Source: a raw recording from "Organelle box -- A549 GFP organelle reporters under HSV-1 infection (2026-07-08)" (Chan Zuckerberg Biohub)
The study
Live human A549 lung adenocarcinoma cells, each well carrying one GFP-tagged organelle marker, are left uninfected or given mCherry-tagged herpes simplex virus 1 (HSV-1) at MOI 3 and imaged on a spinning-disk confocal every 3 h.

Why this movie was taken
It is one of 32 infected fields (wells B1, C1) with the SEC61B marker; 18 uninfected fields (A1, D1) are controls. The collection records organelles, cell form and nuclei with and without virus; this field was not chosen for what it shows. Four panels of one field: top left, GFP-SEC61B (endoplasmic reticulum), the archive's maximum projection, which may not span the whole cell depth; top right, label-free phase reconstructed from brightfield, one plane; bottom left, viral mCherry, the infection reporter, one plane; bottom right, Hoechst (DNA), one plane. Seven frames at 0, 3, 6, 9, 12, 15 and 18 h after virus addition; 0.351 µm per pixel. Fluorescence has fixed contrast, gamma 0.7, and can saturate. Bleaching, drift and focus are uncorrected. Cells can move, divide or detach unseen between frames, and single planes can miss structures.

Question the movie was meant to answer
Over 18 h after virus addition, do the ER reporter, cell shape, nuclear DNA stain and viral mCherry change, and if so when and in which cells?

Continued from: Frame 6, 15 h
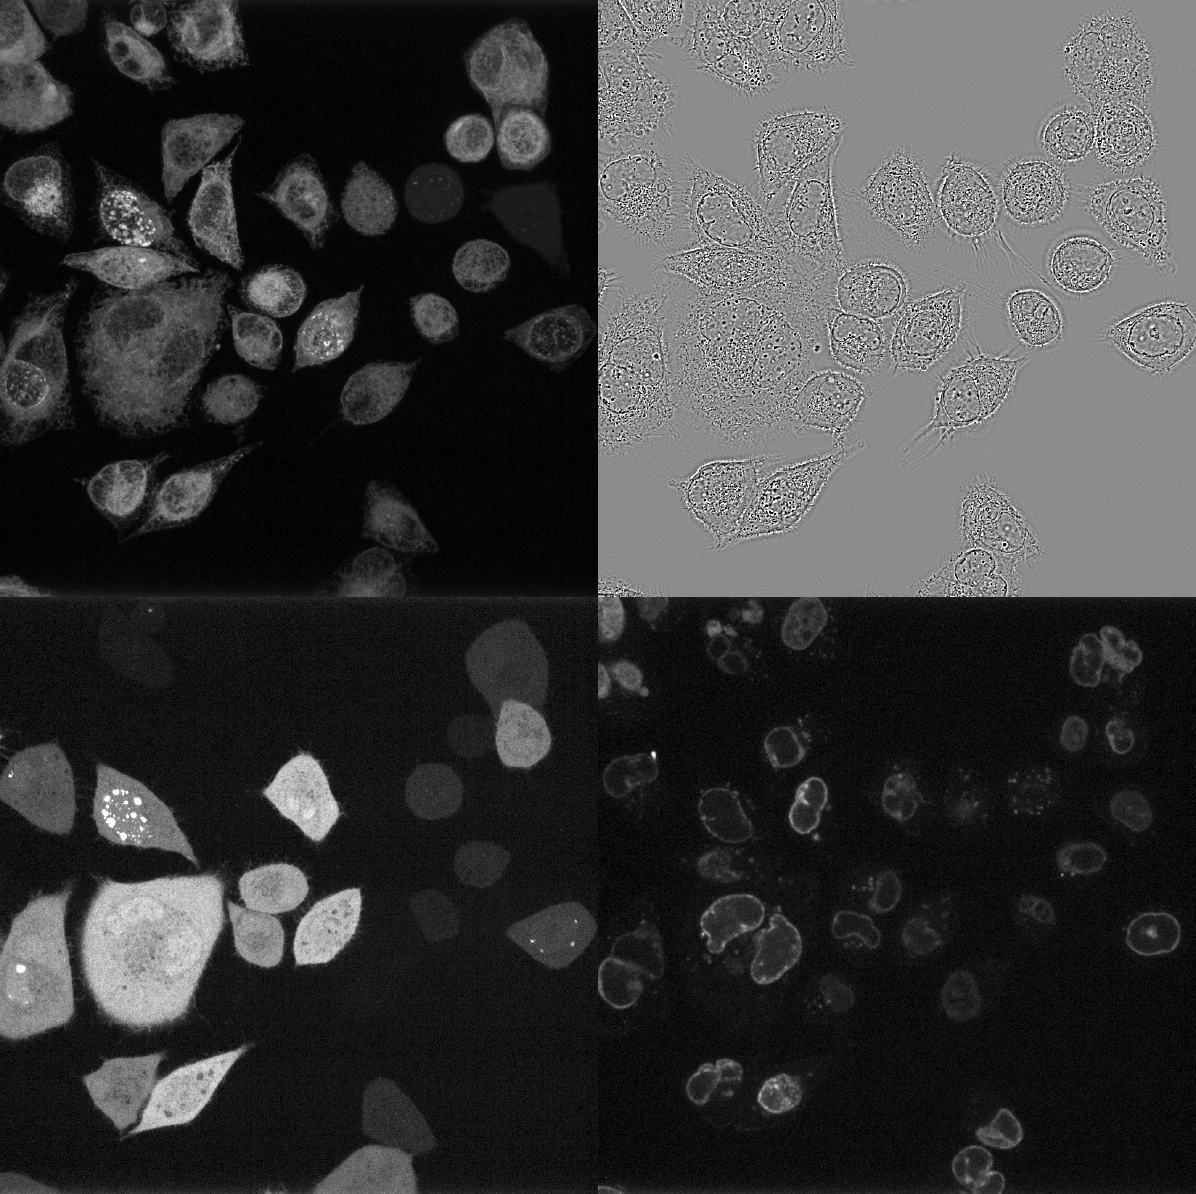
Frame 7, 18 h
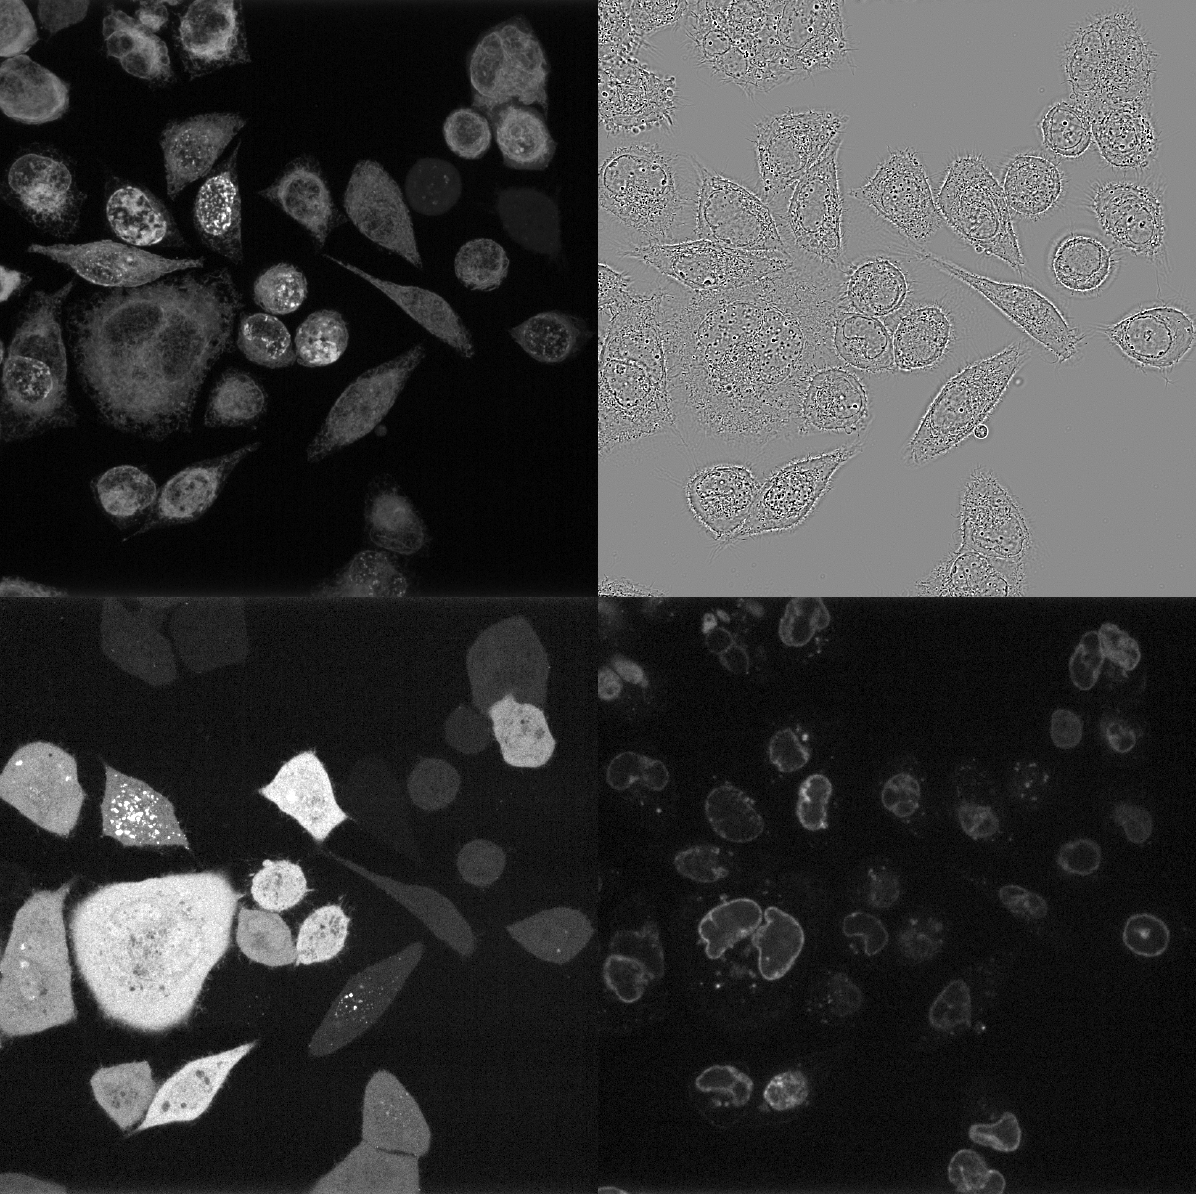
Infection is moving into a later phase: ER membranes are reorganised in more cells, and some strongly positive cells round up again. The three small cells beside the giant one become compact with GFP-SEC61B foci. The upper and lens-shaped ones have dark spaces in bright mCherry, consistent with late cytopathic change. The giant cell brightens but stays spread.

The cell beside the elongated one, whose chromatin rim was already strong, has now added dense ER foci, yet has no visible mCherry. Two more mCherry-negative neighbours, the cell above it and the spindle between the elongated and giant cells, show finer ER foci with Hoechst rims. They are probably infected but reporting late or poorly, so mCherry-negative does not mean uninfected; bleed-through is excluded here.

In the elongated cell, the large round mCherry bodies give way to more numerous, angular ones crowded over the nucleus, some toward its tip. The area they cover rises by about two-thirds, so new accumulation accompanies any break-up or dispersal. Its ER foci have coarsened between them.

Reporter onset continues: the lower cell with retraction fibres, barely positive at 15 h, is now a long spindle with faint mCherry and nuclear-region dots. Two other compact cells also elongate while only weakly positive, so re-spreading does not require strong expression. One GFP-dim cell remains negative.

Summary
HSV-1 turns these lung tumour cells from growing, dividing cells into cells expressing viral genes, out of step with one another. At 0 h the GFP-SEC61B-marked ER is a lacy network around mottled nuclei, and by 3 h one cell has divided and a second probably has. By 6 h many cells have withdrawn their edges, packing ER into the cell body, as mCherry first appears in two cells. By 9 h about a third are positive, several cells have re-spread, and about a third of measurable nuclei show Hoechst rims. From 12 to 18 h mCherry rises strongly and reaches most cells. By 15 h most measurable nuclei are rimmed and both giant-cell nuclei are also larger, consistent with viral replication compartments pushing chromatin outward and swelling the nucleus [PMC6832731], though flattening may contribute. ER foci appear in several cells at 15 h and more at 18 h, when three small cells by the giant one are compact. The giant cell keeps a continuous ER and stays spread, so the outcome differs between cells.

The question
All four readouts change. mCherry onset is clear: none at 0–3 h, two faint cells at 6 h, about a third at 9 h, most by 18 h. Retraction is widespread by 6 h, mostly before visible mCherry: ER-marked cells cover about half the field at 0–3 h, 41% at 6 h and 35% from 12 h. Single cells re-spread, but the field does not recover. Hoechst rims begin by 9 h, look fewer at 12 h, perhaps from focus, and dominate at 15–18 h; general Hoechst dimming also occurs without virus. ER foci arise in a subset at 15–18 h, while total ER change cannot be judged. In three uninfected fields from two wells, cells stay spread and keep dividing, mCherry stays at background, nearly all nuclei lack rims, and comparable focal ER gathering is seen only in cells that look mitotic. Two other infected fields show the same retraction, rims and reporter onset. These changes therefore go with virus, though not every cell's change can be timed or assigned: some mCherry-negative cells also change, and one GFP-dim cell stays negative.

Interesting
1. Retraction may precede reporter onset cell by cell. The giant cell rounds at 6 h, then re-spreads with mCherry at 9 h; a lower cell rounds at 12 h, starts to re-spread at 15 h when mCherry is barely detectable, and is a clearly positive spindle at 18 h. This could mean transient early adhesion loss, then re-attachment; in other cells a viral protein pair helps keep focal adhesions in place [PMC5215335]. Moderate confidence in the order, low in the cause. Test: track single cells every 10 minutes, with mock and UV-inactivated virus.

2. By 18 h three neighbouring cells without visible mCherry have Hoechst rims and ER foci, densest in the one beside the elongated cell, whose rim was strong by 15 h. Infection may outpace the reporter, or carry a defective one. Fairly high confidence that these cells are affected, low in why they are dark. Test: stain for ICP4, ICP8 and a late protein; examine the foci by electron microscopy.

3. mCherry dots over the elongated cell's nucleus enlarge by 15 h, then become more numerous and angular by 18 h while covering more area, with ER foci lying between them; most cells show diffuse mCherry. They could be assembly sites or protein aggregates. High confidence in the pattern, low in its identity. Test: identify the tagged protein, then image z-stacks with capsid and lamin markers.

